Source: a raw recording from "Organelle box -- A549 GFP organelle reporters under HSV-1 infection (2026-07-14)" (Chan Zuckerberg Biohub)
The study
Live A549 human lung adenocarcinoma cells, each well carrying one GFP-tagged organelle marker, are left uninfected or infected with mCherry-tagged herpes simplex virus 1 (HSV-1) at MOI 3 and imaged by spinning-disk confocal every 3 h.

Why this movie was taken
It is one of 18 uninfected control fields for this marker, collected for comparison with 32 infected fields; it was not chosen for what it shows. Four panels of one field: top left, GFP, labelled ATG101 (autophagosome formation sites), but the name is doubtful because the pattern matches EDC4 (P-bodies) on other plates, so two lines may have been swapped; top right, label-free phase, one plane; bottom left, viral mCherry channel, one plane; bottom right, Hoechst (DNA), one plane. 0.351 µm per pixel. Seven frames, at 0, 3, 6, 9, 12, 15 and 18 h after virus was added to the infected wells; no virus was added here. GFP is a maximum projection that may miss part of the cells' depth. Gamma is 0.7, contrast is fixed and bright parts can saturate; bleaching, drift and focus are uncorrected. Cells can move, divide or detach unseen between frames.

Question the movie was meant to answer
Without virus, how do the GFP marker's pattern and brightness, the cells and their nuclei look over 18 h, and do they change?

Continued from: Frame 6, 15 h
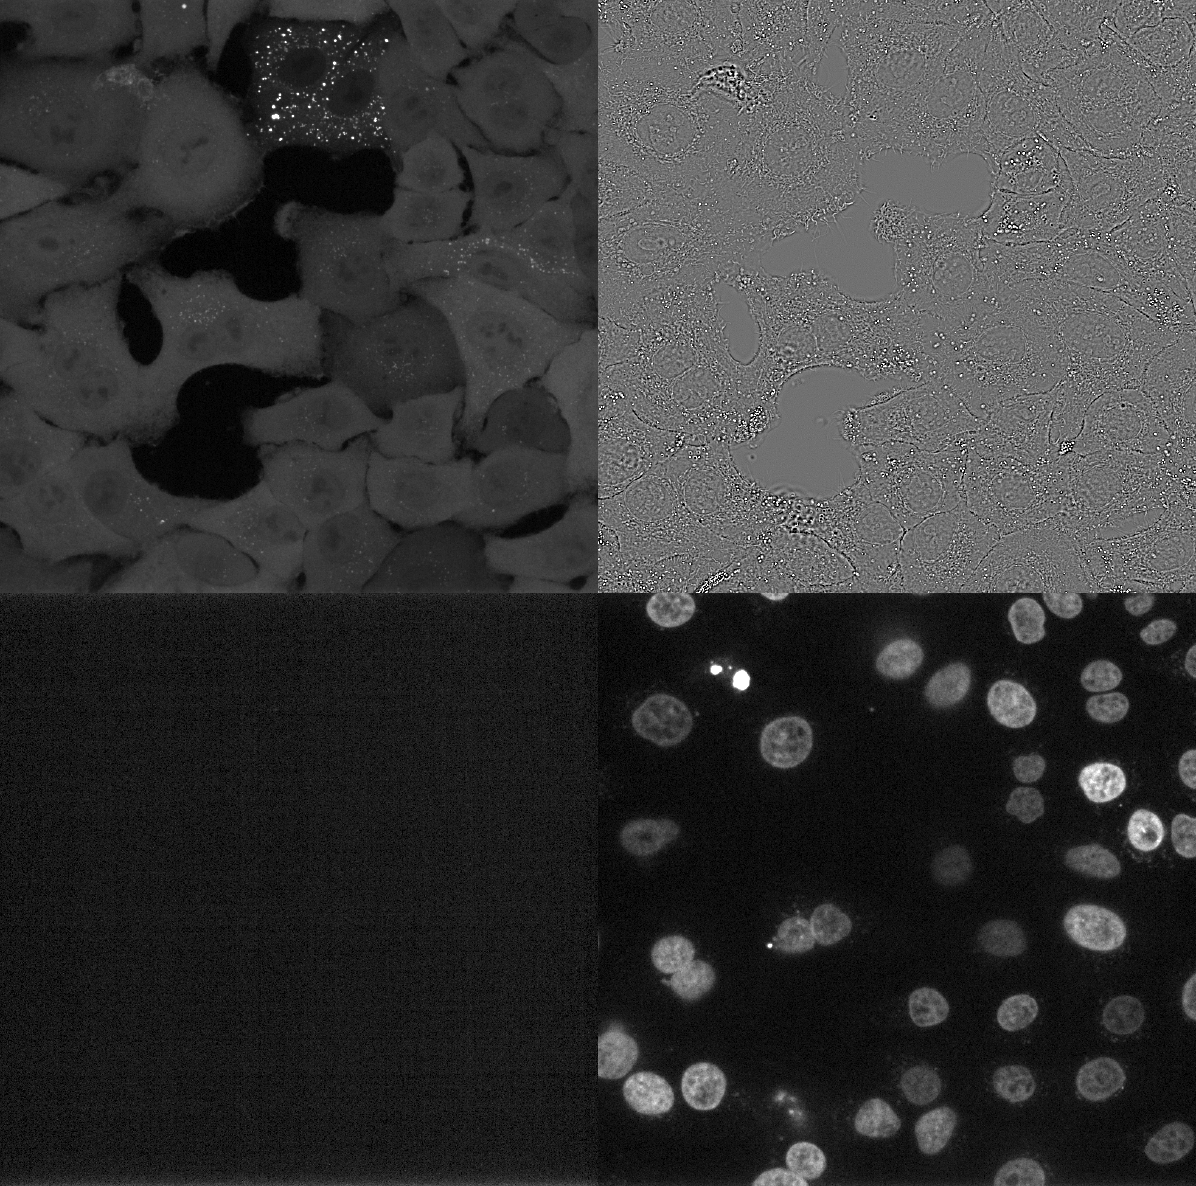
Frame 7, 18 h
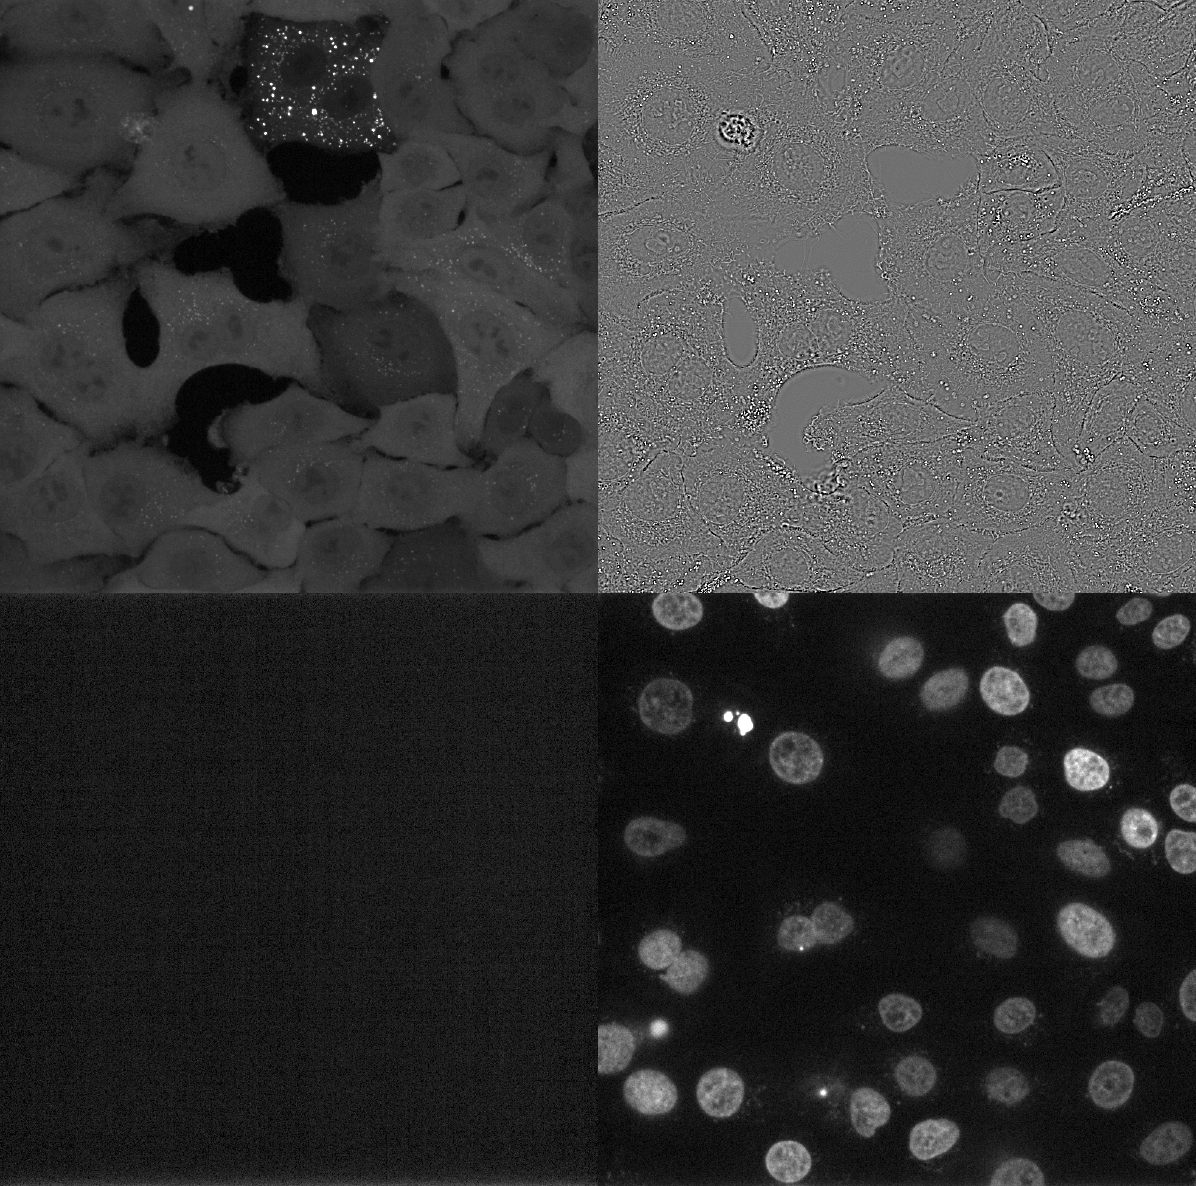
Proliferation and gap closure continue to the end of this baseline. A dim-GFP cell in the lower right divided between frames: two small, decondensed nuclei replace its one, and two rounded, mostly punctum-free bodies occupy its place, so mitosis is complete but spreading is not. A neighbour has pushed a ruffled protrusion, probably an actin-driven lamellipodium, into the largest remaining gap, and the gaps above it have also shrunk.

The upper-left apoptotic remnant has compacted into a round refractile body, its condensed chromatin persisting as two main masses. At the bottom, the second dying cell's specks have reduced to one intense dot. A small, blurred Hoechst-bright body at the lower left may be dead-cell chromatin of unknown origin.

The elongated right-hand cell's puncta have dimmed while the central cell's remain, and the binucleate outlier stays strongly punctate. Without virus, the marker therefore varies between cells and over time, with no sustained overall loss since 3 h. mCherry remains empty, and the ATG101/EDC4 question stays open.

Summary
These A549 cells behave as a healthy proliferating epithelial culture. The GFP-tagged protein divides between a diffuse cytoplasmic pool and puncta, which are either autophagosome formation sites (ATG101) or P-bodies (EDC4). Puncta were plentiful at 0 h and fell by about 85% per cell area by 3 h, while the diffuse pool fell by about 20%. The pool then recovered, exceeding its 0 h level from 9 h and flattening by 12 h, while puncta stayed few, with a brief rise at 12 h. Two mitotic cells at 0 h had re-formed interphase nuclei by 3 h. One cell was caught in late cytokinesis at 6 h, and further divisions were completed between frames by 9, 12, 15 (two) and 18 h. Mitotic cells and most new daughters had even GFP with few puncta, though some parents already had few, and the left-hand daughters regained dots by 6 to 12 h. In other human cells P-bodies disassemble before mitosis and re-form from late cytokinesis (PMC3534667), which fits. Daughters spread and cells crawled inward, probably by actin-driven protrusion, raising coverage from about half to 94% and leaving a few small gaps. One cell died by probable apoptosis by 12 h, and a second was breaking down by 15 h.

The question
The movie answers this partly. Cell and nuclear appearance is clear: cells stay spread, divide and approach confluence, with mostly smooth oval interphase nuclei, little death and an empty mCherry channel in all seven frames. The marker does change. Its diffuse pool dips at 3 h, climbs by about two thirds from 3 to 12 h, then stays level, about 30% above 0 h. Puncta drop steeply between 0 and 3 h and do not return to their first density, except that one outlier stays strongly punctate throughout. Three other uninfected fields, from this well and another, show the same early puncta loss (70 to 83%); the later pool rise is clear in this well but small or absent in the other. The rise argues against cumulative bleaching; recovery from handling and focus remain possible causes of the early drop, and the projection may miss puncta. A focus shift may also explain the 12 h rise, since nuclei blur then in all four fields. Four fields cannot set the normal range, and the pattern cannot decide between ATG101 and EDC4.

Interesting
1. One probably binucleate cell keeps many large puncta for 18 h, their number roughly doubling by 9 h as it spreads and then levelling. Its cytoplasm between puncta is only about half as bright as in other cells, so protein is concentrated in the puncta and higher expression alone is a poor fit. Stress, altered condensation or blocked autophagy could do this. Its persistence is clear; the cause is not. Staining for DDX6, p62 and LC3, with GFP quantified per cell, would separate these.

2. The left-hand cell in mitosis at 0 h seemed to divide fully, then may have become binucleate. A boundary separates its two daughters from 6 to 12 h, but at 15 and 18 h none is visible and the nuclei touch in apparently continuous cytoplasm. Late furrow regression, cell fusion or one daughter sliding over the other would fit. The loss of the visible boundary is fairly sure, binucleation is not. A membrane dye with z-stacks and imaging every few minutes would test this.

3. Small Hoechst specks lie outside several nuclei through most of the movie, and an intense dot stays beside the star-shaped cell's nuclei from 9 to 18 h. The specks could be mitochondrial DNA, dye in lysosomes or mycoplasma; the dot could be a micronucleus or an engulfed apoptotic fragment. Their presence is fairly sure, their identity unknown. Mycoplasma PCR, TFAM, LAMP1 and lamin staining, and z-stacks would help.

